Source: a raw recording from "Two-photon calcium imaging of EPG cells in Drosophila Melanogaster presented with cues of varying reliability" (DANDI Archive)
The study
The authors image EPG head-direction (compass) neurons in head-fixed Drosophila walking on an air-supported ball, with a visual stripe and/or wind as direction cues, to study how cue reliability shapes the head-direction signal and how cues are combined and learned.

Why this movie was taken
It is one of many recordings across flies and cue conditions, not chosen for what it shows. Adult female (fly 40, 60D05/GCaMP7f); bright stripe and wind together, both in closed loop (moving with the fly's own turns). EPG axons tile the protocerebral bridge, which runs across the frame; each half maps the full circle of directions. GCaMP7f brightens with calcium. Top: fluorescence, mean of 12 planes, so depth is lost. Bottom: rise above each pixel's 20th percentile in this clip; leftover brain movement also shows. Three volumes averaged per frame, about 0.33 s apart, 0 to 59.48 s; rigid in-plane motion correction, smoothing, fixed contrast. The excerpt has the most turning of three random stretches. Scale not recorded; view rotated 90 degrees, possibly mirrored. Heading on the ball (cumulative degrees): 0 at 0 s, -52 at 9 s, 50 at 22.5 s, 31 at 28.5 s, 173 at 37.5 s, 339 at 43.5 s, 429 at 58.5 s.

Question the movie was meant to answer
How is EPG activity distributed along the bridge over time, and how, if at all, does it relate to the fly's heading when both cues are present?

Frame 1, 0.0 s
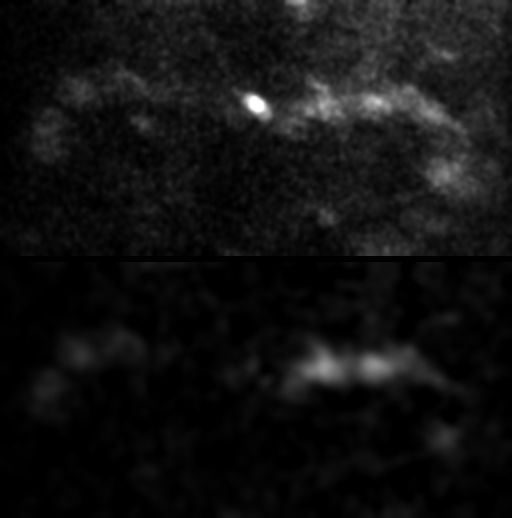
EPG neurons form the fly's compass. Each has dendrites in one wedge of the ring-shaped ellipsoid body and sends an axon to a glomerulus in the protocerebral bridge. In other work, local excitation and broad inhibition sustain a single bump of activity on that ring. The bridge carries two copies, one per half, which shift together along it as the fly turns. Self-motion signals rotate the bump, while visual and wind inputs, carried by ring neurons, anchor it. Here stripe and wind agree and both follow the fly's turns, so the test is whether the bump keeps pace with heading when the cues are rich and consistent.

At the start, EPG axons are already active in a restricted part of the bridge. GCaMP7f calcium is highest in two neighbouring patches in the medial-to-middle part of one half, with weaker activity in the middle-to-lateral part of the other and at the strong half's lateral end. The two active zones lie roughly one half-bridge apart, as expected for paired copies, though their unequal strength could reflect labelling or imaging depth. The intense spot near the midline nearly vanishes in the change map, so it is steady brightness, not a bump. One frame cannot link this position to heading.

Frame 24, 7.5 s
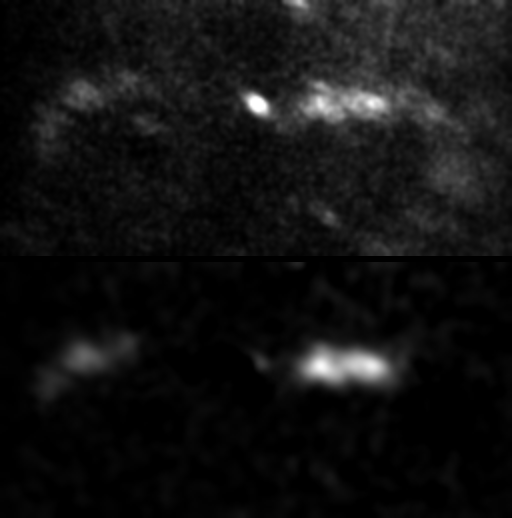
The EPG population sharpens its bump more than it moves it. Calcium sags at about 1.0 s, recovers unevenly, dips again at 6.9 s and then climbs steeply from 7.2 s in the same two neighbouring patches of the stronger half. The lateral flank and end of that half have meanwhile gone quiet. The weaker half changes in parallel, its diffuse activity gathering into one main patch, as expected if both copies read out a single ring state. Because some axons brighten while others dim, a uniform change in focus is unlikely.

The climb comes with a turn: heading goes from -5 degrees at 6 s to -45 at 7.5 s. In other work EPG bump amplitude varies with turning speed [PMC5440168], so turn-related drive probably strengthens recurrent excitation here while inhibition suppresses competitors; walking speed is not shown.

The turn is worth nearly one glomerulus, since eight glomeruli per half span the circle, yet across both halves the bump has shifted only about 10 degrees. At this moment the ring is behind the fly.

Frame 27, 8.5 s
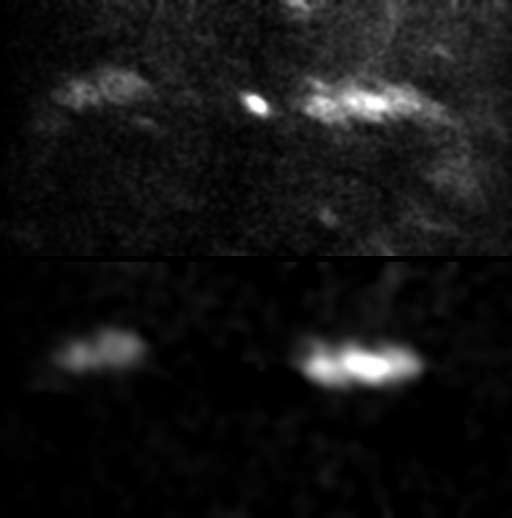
The EPG bump now moves along the bridge as well as strengthening. In the stronger half, calcium leadership passes from the medial patch to its lateral neighbour by 7.8 s, and a third, still more lateral patch joins from 8.2 s. In the weaker half, the lateral end fades while the medial patch rises to draw level with its neighbour. Both copies therefore travel the same way along the bridge, lateral in one half and medial in the other, as expected if both read out one rotating ring state. The midline spot stays put and patches change strength in place, so brain movement is not the cause.

The bump rotates by about 35 degrees in one second, while heading is already -45 degrees at 7.5 s and reaches only -52 at 9 s. The ring therefore catches up with a turn mostly made just before: since 6 s both bump and heading have moved about 45 degrees. In other work, PEN neurons on one side of the bridge push the bump around the ring during turns, responding roughly 0.1 s after the rotation [PMC5440168]; they are not imaged here. That delay and GCaMP kinetics could explain part of the lag. The trailing patch stays active, so the bump is broad. A turn the other way should reverse this movement.

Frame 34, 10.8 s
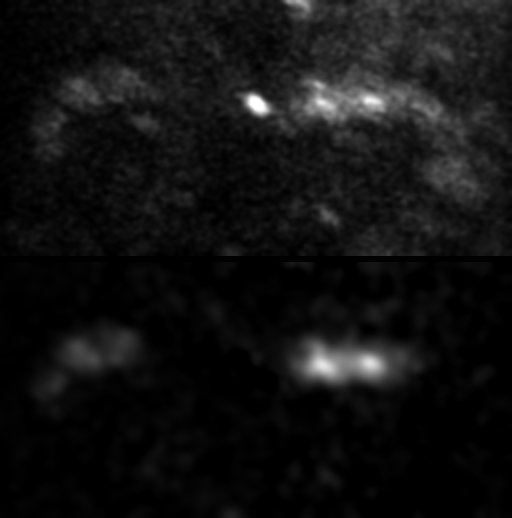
The EPG bump weakens and shifts back the way it came as the fly turns back. In the stronger half, calcium holds until about 9.5 s, then falls most in the central and lateral patches, so by 10.8 s the medial patch has drawn level with or slightly passed its neighbour. In the weaker half, the medial patch fades below its neighbour and the lateral end, silent at 8.5 s, lights up from about 10.1 s. Both copies have thus reversed together, medially in one half and laterally in the other, by about 30 degrees or two-thirds of a glomerulus.

Heading goes from -52 degrees at 9 s to -34 at 10.5 s, so the reversal predicted for an opposite turn is seen, at a similar size. In the stronger half the shift comes mainly from selective loss, but the gain at the weaker half's lateral end argues against fading alone. The lower amplitude probably reflects weaker drive to the ring; GCaMP7f decay, with a half-time near 0.3 s in fly neurons [PMC10060165], is too quick to explain a decline over more than a second.

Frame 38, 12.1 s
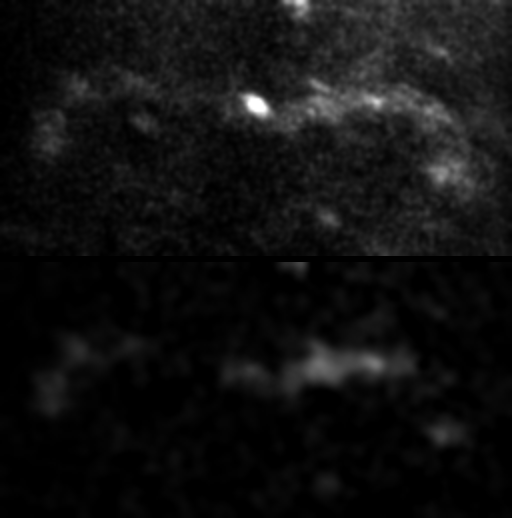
The EPG bump is losing amplitude and spreading out, while its balance keeps shifting in the reversed direction. In the stronger half, the central patch drops first, so the medial patch leads from 11.1 to 11.8 s, then falls steeply by 12.1 s, leaving weak calcium across several glomeruli. In the weaker half, the middle patches fade faster than the lateral end, which comes to rival them.

At 12.1 s weak calcium also appears beside the midline and at the stronger half's lateral end. Because the two ends of each half represent neighbouring directions on the ring, this could be a medially moving bump starting to wrap around. However, a spot outside the bridge brightens too, so a slight focus change may contribute, and one frame cannot settle it.

Heading rises from -34 degrees at 10.5 s to -7 at 12 s, so the shift follows a continuing turn. The bump appears to move nearly a whole glomerulus, more than the turn, but with activity this weak and spread its position is uncertain. Weaker excitatory drive probably leaves the ring less able to hold a sharp peak.

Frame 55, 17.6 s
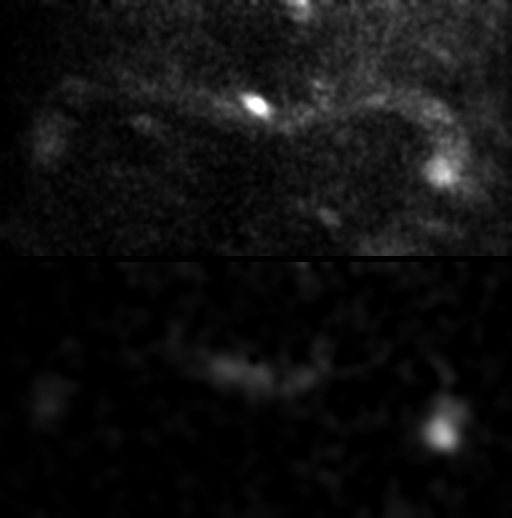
The EPG bump first re-forms, then passes around the ring's seam. By 13.1 s calcium has recovered in the stronger half's medial patch, with a partner near the weaker half's lateral end, so the collapse at 12.1 s was a transient dip. This step back matches a small turn back, from -7 degrees at 12 s to -26 at 13.5 s. The bump fades again by 15.7 s as the stronger half's lateral end brightens. The medial patch briefly regains the lead at 16.7 s, then drops out by 17.6 s, leaving that lateral end dominant and weak calcium on both sides of the midline.

This supports the wrap suspected earlier: the stronger half's bump leaves medially and reappears laterally, while the weaker half gains activity at its medial end and keeps a dim lateral end. The opposing changes argue against brain movement.

The final crossing fits the turn from -9 degrees at 16.5 s to 35 at 18 s. The first approach to the seam does not: heading is -9 degrees at both 15 and 16.5 s while the bump swings about 40 degrees ahead and back. A weak bump wavering between neighbouring states is the likelier reading, though a brief turn between heading samples is possible.

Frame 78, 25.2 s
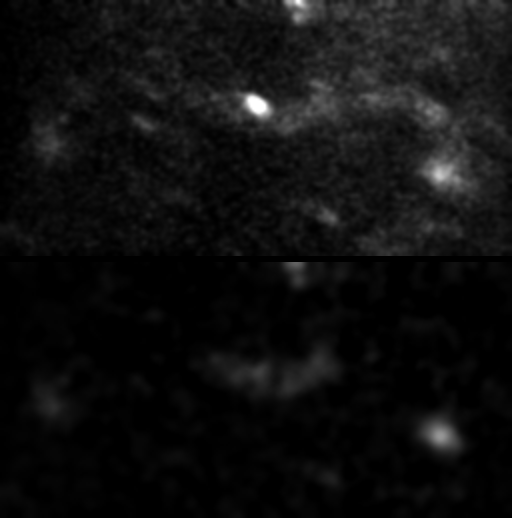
The EPG bump has parked at the ring's seam. From 17.6 to 25.2 s calcium stays in the stronger half's lateral end, with weaker activity at the weaker half's lateral end and on both sides of the midline. The middles of both halves stay quiet, so the wrap has held and the ring keeps one direction, though at low amplitude.

Around that position the balance wavers by less than a glomerulus. At 19.0 s, and again from 22.2 to 24.2 s, the stronger half's medial patch gains; the weaker half's lateral end rises by 23.9 s as the stronger half's lateral end dims, recovering by 25.2 s. Small turns may drive part of this: heading slips from 35 to 28 degrees between 18 and 19.5 s, and from 50 to 33 between 22.5 and 24 s, then returns to 43 at 25.5 s. The second shift starts slightly before its turn is recorded, so some of it is probably the weak bump's own wobble, and a spot outside the bridge also brightens, so focus may contribute.

Heading stays between 28 and 50 degrees throughout, so a parked bump is what a compass should show. Agreeing stripe and wind may be holding it there. Low amplitude could reflect little turning or walking, or sparser sampling of these glomeruli.

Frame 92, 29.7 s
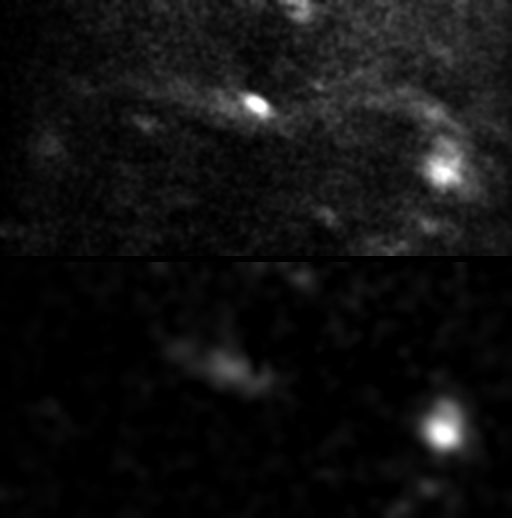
The EPG bump strengthens and begins to leave the seam, continuing in the direction it wrapped. Until about 27.5 s the ring stays weak and divided: the stronger half's lateral end dims while calcium persists at both sides of the midline and at the weaker half's lateral end. That lateral patch then recovers, adds a shoulder on its medial side, and brightens steeply between 29.1 and 29.7 s. In the weaker half, activity builds just beside the midline and spreads laterally. The stronger half's medial patch and the weaker half's lateral end, the trailing side of the wrap, nearly go silent by 29.7 s.

Both copies thus resolve onto one side of the seam, probably as recurrent excitation and inhibition favour one state. The opposing changes argue against defocus alone, although a spot outside the bridge also dims.

The surge coincides with a turn. Heading sits at 34 to 31 degrees from 27 to 28.5 s, then heads for 89 at 30 s, and the bump moves about 40 degrees between 28.5 and 29.7 s, close to what that turn predicts. Turn-driven PEN input is a probable cause of both the movement and the sharper peak.

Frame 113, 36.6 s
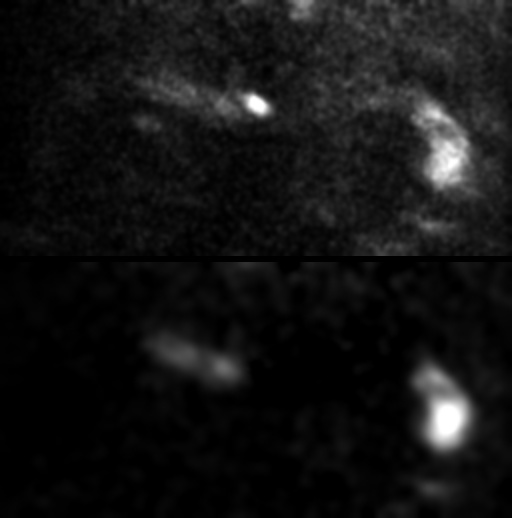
The EPG bump gains amplitude and, after a hesitant start, moves on from the seam. In the stronger half, the medial shoulder reaches out by 31.4 s but withdraws by 33.3 s, leaving the lateral end dominant. The next patch medially flickers up at 34.3 s, fades again, and rises for good only from 36.3 s; by 36.6 s it is clear and the main peak has also shifted slightly medially. In the weaker half, calcium beside the midline fades by 36.6 s while activity farther lateral gains. Both copies thus continue in the wrap direction, and the steady midline spot argues against brain movement.

The hesitation suits the fly's own pause: heading is 106 degrees at 31.5 s and 101 at 33 s, before climbing to 142 at 36 s. Over the whole interval heading turns about 75 degrees and the bump only about 35, so the ring ends roughly half a glomerulus behind. A true lag, a drifting offset or unequal spacing and labelling of glomeruli could each cause this. The growing amplitude probably reflects stronger drive during movement, but some glomeruli may also be better labelled.

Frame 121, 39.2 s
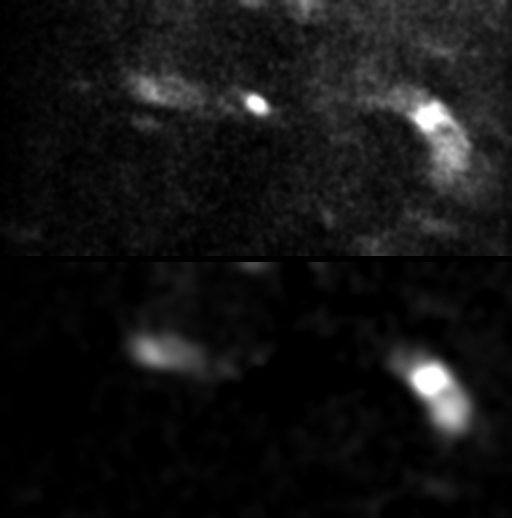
The EPG bump completes a handover to the next glomerulus, still in the direction it took away from the seam. In the stronger half, calcium in the medial neighbour climbs quickly to match the lateral patch by 37.6 s and takes the lead by about 37.9 s. The balance then hardly changes until 38.9 s, after which the lateral patch falls faster and a third, more medial patch begins to glow at 39.2 s. In the weaker half, activity beside the midline dwindles and the lateral patch becomes dominant by 39.2 s. The paired shift, with amplitude kept high, indicates rotation of one ring state rather than collapse and re-formation.

The bump follows the turn's rhythm. It moves as heading rises from 142 degrees at 36 s to 173 at 37.5 s, almost stops while heading creeps to 186 at 39 s, and starts again as the turn resumes. Over the interval both move about 35 degrees, so the earlier shortfall neither grows nor closes. The two-second overlap of neighbouring patches far outlasts GCaMP7f decay, about 0.3 s in fly neurons [PMC10060165], so it is mostly shared firing across a broad bump.

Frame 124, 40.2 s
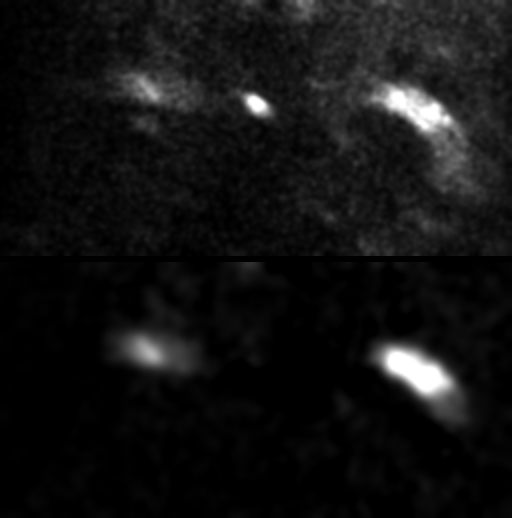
The EPG bump keeps rotating in the same direction, now faster than in the previous handover. In the stronger half, the third, more medial patch climbs steadily from a faint glow at 39.2 s to match the central patch by 40.2 s, while the lateral patch fades to a dim tail. In the weaker half, the lateral edge extends and activity nearer the midline withdraws, although its brightest patch stays the same. The leading side gains as the trailing side loses, so the ring state slides through adjacent EPGs rather than jumping.

Across both halves the bump rotates by about 25 degrees in this second. Heading goes from 186 degrees at 39 s to 218 at 40.5 s, about 21 degrees per second, so bump and fly now turn at matching rates. Turn-driven PEN input is probably exciting the leading EPGs while inhibition silences those behind; GCaMP decay lengthens the tail a little. Both leading patches are near display saturation, so which is stronger is uncertain.

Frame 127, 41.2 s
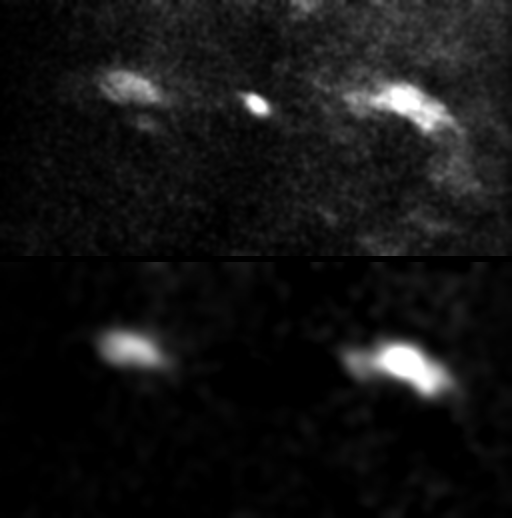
The EPG bump keeps rotating in the same direction, recruiting a fourth, more medial patch in the stronger half. Calcium in the dim lateral tail drains first, mostly by 40.5 s, while the two leading patches stay near saturation. A faint glow appears medially at 40.9 s and becomes a distinct patch by 41.2 s, as the central patch shrinks and the third patch takes a clear lead. In the weaker half, activity withdraws from the midline side and the peak moves laterally to the next patch. Its peak steps from patch to patch, but the centre of its activity advances with the other half's, so both copies rotate together.

The new patch brightens beside an already active one, as expected if turn-driven input recruits EPGs just ahead while inhibition trims those behind. The midline spot stays fixed, arguing against brain movement.

Heading passes 218 degrees at 40.5 s on its way to 275 at 42 s. Since 37.5 s both bump and heading have turned about 70 to 75 degrees, so the ring is keeping pace, with its earlier offset of roughly half a glomerulus carried along.

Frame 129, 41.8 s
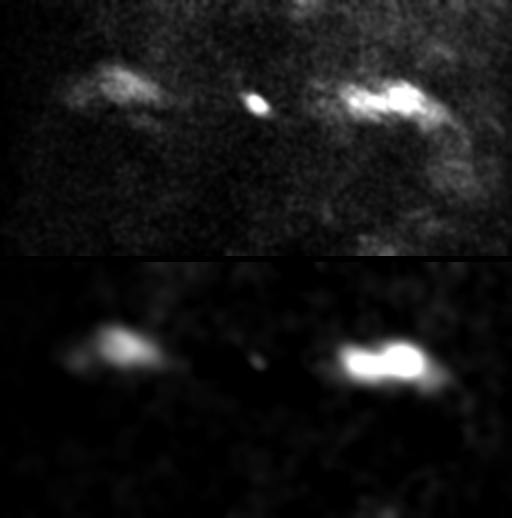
The EPG bump keeps rotating in the same direction, slightly faster. In the stronger half, the fourth, most medial patch climbs from a modest signal at 41.2 s to near display saturation by 41.8 s, joining the third patch. The central patch behind them falls to a dim shoulder. In the weaker half, the main patch holds its strength and a new, more lateral patch begins to glow at 41.8 s, so the second copy is also recruiting EPGs ahead.

The bump rotates by about 20 degrees in 0.65 s, a little over 30 degrees per second. The fly is turning faster too, averaging 38 degrees per second between 40.5 and 42 s against 21 in the previous 1.5 s. The bump's speed-up therefore follows the turn rather than being a catch-up. Stronger turn-driven PEN input is a probable cause, with inhibition clearing the trailing EPGs.

The midline spot appears faintly in the change map but stays put, so any slight focus or brain movement cannot explain these opposing changes.

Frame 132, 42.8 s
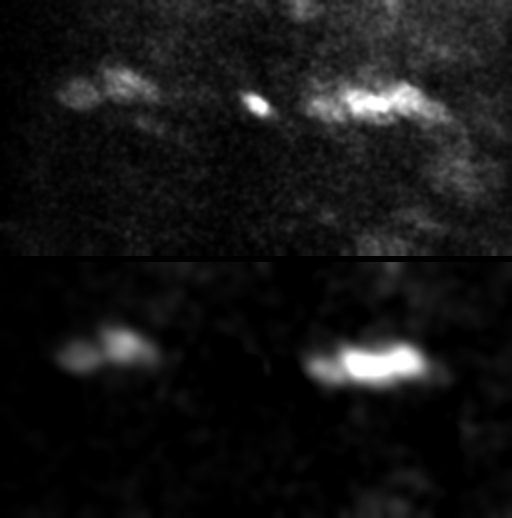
The EPG bump keeps rotating in the same direction but falls behind a fast turn. In the stronger half, a fifth, still more medial patch appears faintly at 42.2 s and is distinct by 42.8 s. The third and fourth patches are now about equal, both near saturation in the change map, and the central shoulder behind them fades. In the weaker half, the new lateral patch brightens steadily while the main patch dims, so both copies recruit EPGs ahead and release those behind together.

The bump rotates about 20 degrees in this second. Heading, already 275 degrees at 42 s, is rising at about 43 degrees per second, the fastest of the clip so far, and so gains about twice that. The offset therefore widens from roughly half a glomerulus to about one. The ring may follow fast turns with reduced gain or a delay, and saturation or uneven labelling may exaggerate the gap.

The rotation itself continues to be orderly, each new patch adjoining an active one, as expected of a moving bump.

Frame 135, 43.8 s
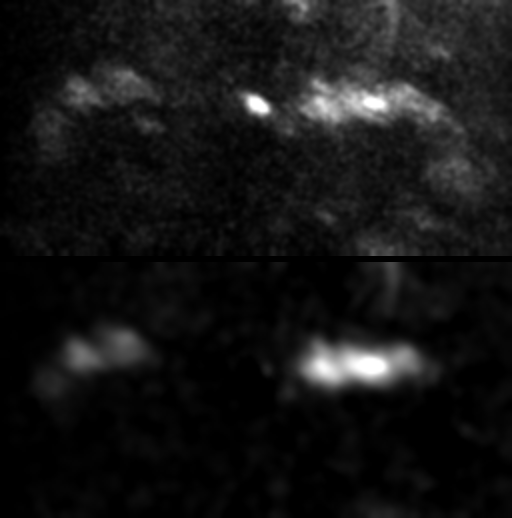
The EPG bump keeps rotating in the same direction while the fly's turn ends. In the stronger half, calcium in the fifth, more medial patch climbs quickly by 43.1 s and approaches the fourth by 43.5 s. The third patch falls steadily to a shoulder. In the weaker half, the lateral patch rises to match or slightly exceed the fading main patch by 43.5 to 43.8 s, as a still more lateral patch begins to glow at 43.8 s. Both copies thus advance by about 40 degrees, nearly a glomerulus.

Heading has reached 339 degrees at 43.5 s, 21 degrees short of its starting direction. The bump is back near its 0 s zone in both halves, but about 40 degrees short: at the start the fifth patch was clearly ahead of the fourth. The pattern looks more like that near 10 s, when heading was about -35 to -45 degrees. This supports a largely stable mapping over nearly a full turn, probably anchored by stripe and wind, with the ring trailing by roughly half to one glomerulus.

The dimming may reflect weaker drive as turning stops, although slight focus change is possible.

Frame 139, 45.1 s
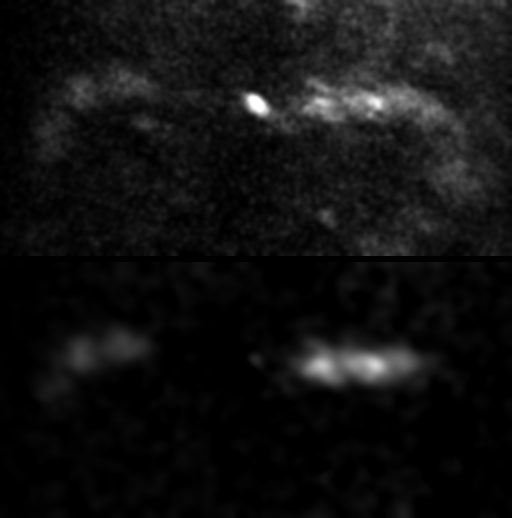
The EPG bump stops rotating and loses amplitude where it stands. In the stronger half, the third, fourth and fifth patches all dim in place. The fourth keeps its lead until about 44.8 s and is level with or slightly below the fifth by 45.1 s, but no new patch is recruited medially and the trailing third patch is not cleared. In the weaker half, the two main patches fade together and the dim lateral one gains nothing, so both copies hold nearly the same ring state.

The fly has stopped turning: heading is 339 degrees at 43.5 s and 338 at 45 s. With little turn-driven PEN input, recurrent excitation and inhibition can probably hold the bump in place. The ring still sits about 30 degrees behind the heading it should show, so the gap is not only a brief response delay.

The peak falls by about a third within 1.3 s at a fixed bump position. It therefore reflects a change in drive, probably the end of the turn or slower walking, rather than different labelling of the glomeruli. A streak outside the bridge also fades, so a focus change may contribute, although the midline spot stays bright.

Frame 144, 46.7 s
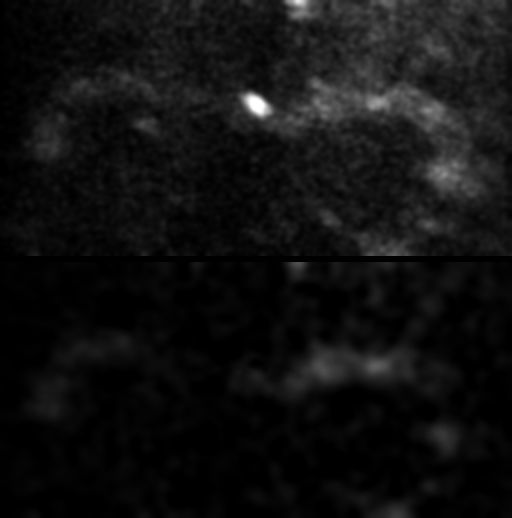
The EPG bump collapses to low amplitude and broadens, while what remains drifts on in its previous direction. In the stronger half, the fourth patch dims first, letting the fifth lead from about 45.4 to 46.4 s. Both then sink to similar weak levels by 46.7 s, while faint calcium extends toward the midline from about 45.8 s. In the weaker half, the main patches nearly fade out and the lateral end outlasts them, becoming the brightest part by 46.7 s. The copies therefore lean the same way, although the third patch lingers as a shoulder.

Heading moves only from 338 degrees at 45 s to 358 at 46.5 s, but the bump drifts further, about 50 degrees, so the gap left after the fast turn closes. External cues may be pulling a weak bump back to its mapping, though its position is less certain when activity is this low.

The state resembles the dip at 12.1 s, which occurred in nearly the same bump position. Either drive to the ring falls at these moments or these glomeruli are poorly labelled or sampled. The stronger half's lateral end glows at 46.7 s, which could be the start of another wrap, but a spot outside the bridge brightens too, so a focus change may contribute.

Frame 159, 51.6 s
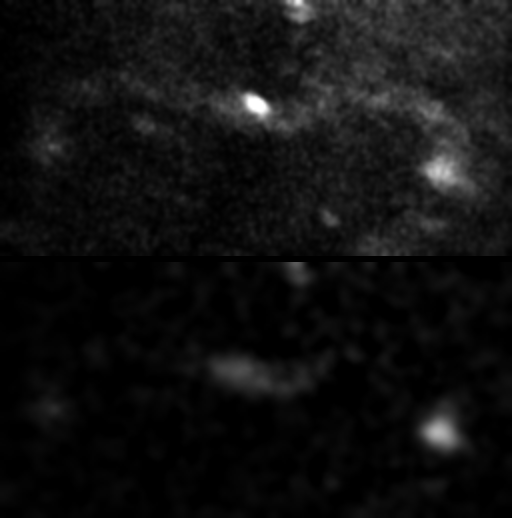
The EPG bump passes around the ring's seam a second time, confirming the wrap suspected at 46.7 s. It does not go smoothly. The stronger half's lateral end first brightens at 47.4 s, with weak activity on both sides of the midline; then that half's medial patch regains strength around 48.4 s while the lateral end dims to a faint glow by 49.0 s. From 50.0 s the balance flips again. The lateral end brightens steadily and dominates by 51.6 s as the medial patches drain. In the weaker half, the lateral end persists until about 51.0 s, then fades, while calcium gathers beside the midline. These opposing changes in both copies argue against a focus change.

Heading explains part of this. It slips from 358 degrees at 46.5 s to 348 at 48 s, then rises to 368 at 49.5 s and 390 at 51 s, so the retreat and the final crossing both go the fly's way. The first excursion does not: the bump jumps about 45 degrees ahead at 47.4 s with no turn recorded, as in the first wrap. A weak bump probably wavers between neighbouring states before inhibition lets one win.

At 51 s heading is 30 degrees on the circle, and the same position was held a lap earlier at 50 to 28 degrees. This supports a stable mapping, probably anchored by stripe and wind.

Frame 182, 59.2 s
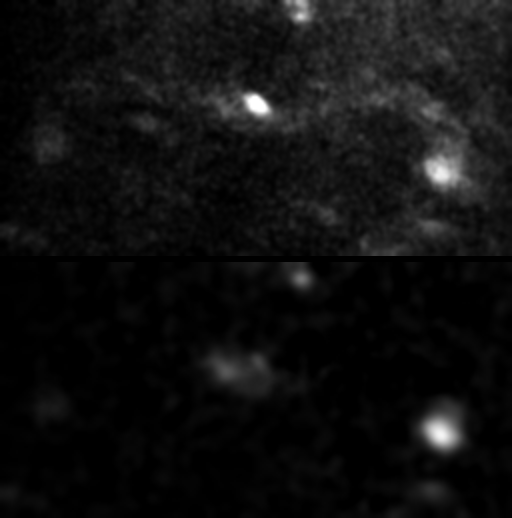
The EPG bump settles on the far side of the ring's seam, after one brief step back across it. The stronger half's lateral end leads until 54.6 s, apart from a small wobble at 52.9 s. It weakens from 54.9 s and at 55.6 s drops sharply, while that half's medial patch takes over and the weaker half's lateral end stays up. By 56.5 s this has reversed: the lateral end is bright again, its partner lies beside the midline in the weaker half, and both hold to 59.2 s as the trailing side fades. A spot outside the bridge also brightens, but it stays bright after the bump has returned, so focus alone cannot explain the step.

The step is a compass response to a short turn back. Heading goes from 400 degrees at 54 s to 377 at 55.5 s and then to 423 at 57 s; the bump swings back about 35 degrees and forward about 45 over the same seconds. So even a weak bump at the seam follows turns of about half a glomerulus.

Heading is 429 degrees at 58.5 s, or 69 on the circle, within one glomerulus of the 50 to 28 degrees held here a lap earlier. That supports a stable mapping, but agreeing cues cannot show whether stripe, wind or self-motion maintains it.

